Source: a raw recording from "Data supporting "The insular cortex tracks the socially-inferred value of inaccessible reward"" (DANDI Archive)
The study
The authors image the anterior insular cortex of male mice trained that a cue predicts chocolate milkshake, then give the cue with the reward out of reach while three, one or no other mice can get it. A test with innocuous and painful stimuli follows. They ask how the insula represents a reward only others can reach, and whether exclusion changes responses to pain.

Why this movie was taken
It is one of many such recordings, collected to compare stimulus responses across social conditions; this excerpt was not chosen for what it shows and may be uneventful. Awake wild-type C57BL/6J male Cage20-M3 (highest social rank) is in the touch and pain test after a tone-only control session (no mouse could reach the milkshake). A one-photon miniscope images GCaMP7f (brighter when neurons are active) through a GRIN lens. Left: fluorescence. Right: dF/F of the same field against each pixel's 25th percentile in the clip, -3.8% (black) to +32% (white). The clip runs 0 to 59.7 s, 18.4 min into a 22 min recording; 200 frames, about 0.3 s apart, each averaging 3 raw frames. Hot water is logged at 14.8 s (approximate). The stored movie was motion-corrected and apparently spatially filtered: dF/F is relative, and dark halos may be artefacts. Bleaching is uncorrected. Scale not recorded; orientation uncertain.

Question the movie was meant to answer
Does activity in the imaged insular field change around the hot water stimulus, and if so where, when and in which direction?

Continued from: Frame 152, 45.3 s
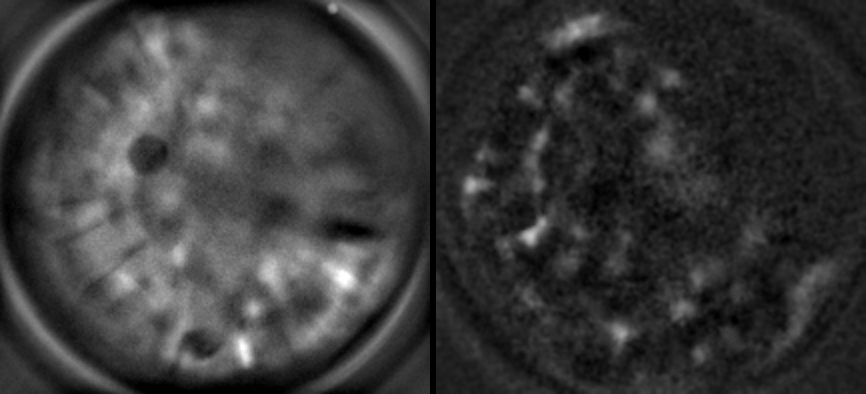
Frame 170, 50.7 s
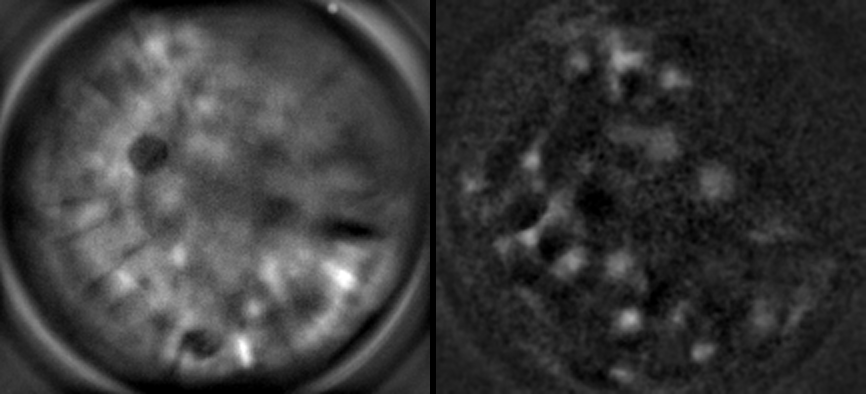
Thirty to 36 s after the logged hot water, insular activity again passes between scattered cells. By 46.2 s, an upper interior source and one beside the arc-side cluster brighten together, then dim over several seconds. The upper interior source has the same position and outline as one that fired near 3.6 s, so a cell silent for about 40 s is active again. Its slow fade repeats the earlier one and fits slow calcium clearance, though lingering spikes could contribute. Shared input could explain the joint onset, but so could coincidence. Two compact sources near the lower margin follow by 48.9 s and stay bright, and another lower interior source stands out only at 50.7 s.

The round interior glow strengthens to about 48.0 s, then spreads sideways as a second appears beyond it by 49.8 s, suggesting out-of-focus cells or neuropil taking turns.

On the arc side, the beaded column collapses by 47.1 s into one bright spot with a thin tail, as one of its cells rises by about 16% while the others fade, and a branched ridge forms between dark patches that may be halos of the surrounding sources. The rim bands fade too. This late turnover remains poor evidence of a heat response.

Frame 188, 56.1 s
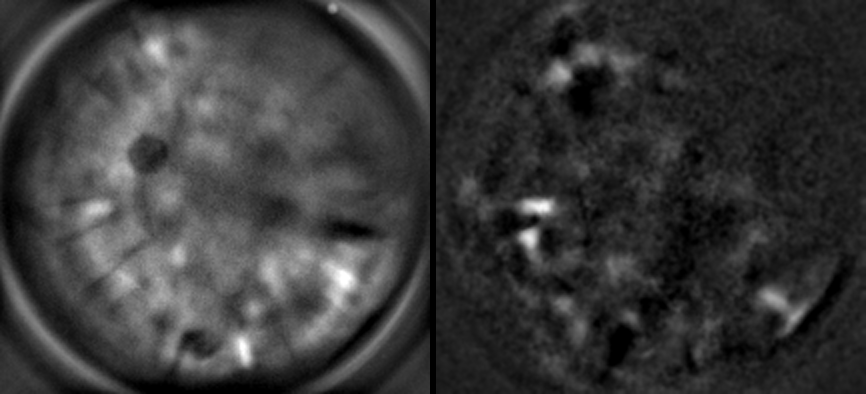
Thirty-six to 41 s after the logged hot water, insular activity first subsides, then several separated cells begin to fire within about a second and a half. The arc-side and interior sources and the round interior glow fade over two to four seconds as calcium clears. The compact lower interior source also dims slowly until 55.2 s. On the arc side, the branched ridge shrinks by 53.4 s to one compact spot that stays bright, so a repeatedly firing cell is plausible there, despite the dark spot beside it. Two small sources nearer the lower margin emerge by 55.2 s and persist, perhaps newly active cells.

From about 54.6 s, a bar above the arc-side spot, two sources in the upper cluster and a patch near the lower lens edge all climb, each by 15–30% by 56.1 s. Their onsets are staggered by several frames and the lens rim and quiet tissue do not jump, so this favours a loosely shared bout of firing over a brain shift. The bar also brightens strongly in the fluorescence. Only the dark patch near the lower vessel-like shadow switches within about a frame, as slow calcium signals do not, so local vessel or tissue movement is likely there and it is poor evidence of inhibition.

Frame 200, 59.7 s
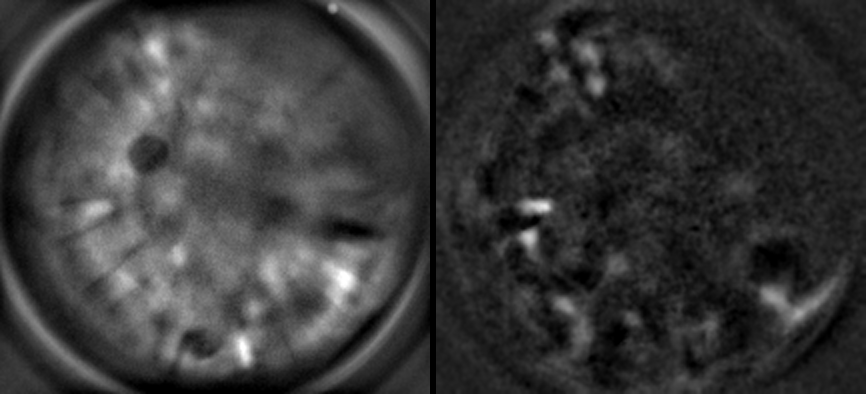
Insular activity ends the clip confined to scattered spots, 41 to 45 s after the logged hot water. The arc-side bar holds its peak to about 57.3 s, then dims over two seconds, and the upper-cluster sources and the patch near the lower lens edge fade at a similar pace. That shared shape, a climb of a second or two and a slow fall, is the signature of calcium transients in cells that have just fired. A faint interior glow peaks around 57.3 s and fades, probably neuropil or out-of-focus cells.

In the upper cluster, a compact source appears by 57.9 s where a dark spot had been, then holds, so another cell is probably firing; thin strands and another spot follow by 58.5 s. The lens-edge arc brightens gradually to the end, perhaps from a source smeared at the edge, and the dark patch deepening nearby may be its halo, so it is poor evidence of inhibition.

Across this single trial, the field shows staggered turnover before and after the stimulus, with no clear shared, heat-locked increase or decrease; a weak or sparse response remains possible.

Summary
The anterior insula combines taste, visceral, thermal and painful inputs with motivational and social signals. Here GCaMP7f reports calcium entering insular neurons as they spike. In this awake mouse, activity passed between small, scattered groups of cells rather than rising across the field. Before the logged hot water at 14.8 s, one strong source near the lens margin grew to a peak near 4.5 s and then slowly faded, the lower field and the upper-margin cluster brightened together at about 8–9 s, and a further bout of about a dozen sources began at 11–13.5 s. It included an arc along the upper-side lens edge, faint from 12.6 s, which kept brightening to about 20.5 s. A few more arc-side sources joined at 16.5–18 s, then most faded by 26.7 s. Patchy activity returned from about 27 s, and handovers continued to the end, with diffuse glows probably from neuropil or out-of-focus cells and a last loosely shared bout at 54.6–57 s. Sources typically rose in a second or two and then lost half their signal in about 2.4 s (median), much slower than the sensor itself. The streaks at the lens edge behaved in the same way, and the tissue moved too little to explain them, so most are probably cells stretched by the lens. The clearest brain shift, still tiny, came near 33 s.

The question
The movie answers partly. Activity changed after the hot water, but no clear shared increase or decrease was locked to it. New transients started at an ordinary rate in the three seconds after the log time (34, against a median of 30 per three seconds). A pinprick recording from another mouse reached 77 against 33 around its stimulus, though that brain also shifted. The best candidate for a response is the arc-side sector, whose mean activity was highest near 17 s. Its rise began near 12.6 s, however, so it either preceded the heat or the logged time is late by about two seconds. The broader decline from about 19.5 to 26.7 s is not good evidence of suppression, because it is mostly calcium clearing from cells that had fired at 12–20 s, and earlier cells faded the same way. A large, sustained, field-wide response is therefore unlikely in this trial, but a weak, sparse or delayed one cannot be excluded with one approximately timed stimulus.

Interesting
1. The same cells return at irregular intervals. A side-margin source fired with the same outline near 7.5, 13.8, 28.2 and 43.5 s, the strong lower source at the start and at 30.6 s, and an upper interior source at 3.6 and 46.2 s. This could reflect ensembles reactivated by ongoing thought-like or bodily state, or random recurrence. I am confident of the recurrence and unsure of its cause. Cell extraction, comparison with shuffled traces and a record of behaviour would test it.

2. Signals fade slowly and smoothly, with time constants mostly of 3–7 s, in this recording and in two others of the dataset. Slow calcium clearance, calcium buffering by the sensor, or firing that tapers could each cause this. Confidence in the slow decay is high, in its cause low. Two-photon imaging with electrophysiology, or comparison across expression levels, would resolve it.

3. Activity lies mainly in a crescent along one side and the lower field, leaving the upper opposite sector near baseline. That sector's fluorescence also stayed steady while the active regions dimmed by about 1% over the minute, so simple bleaching does not explain the dimming. The quiet sector could mark a functional or laminar boundary, but weaker expression, focus or tissue damage is equally plausible. I am confident of the pattern and unsure of its meaning. Other sessions, focal planes and histology would test it.

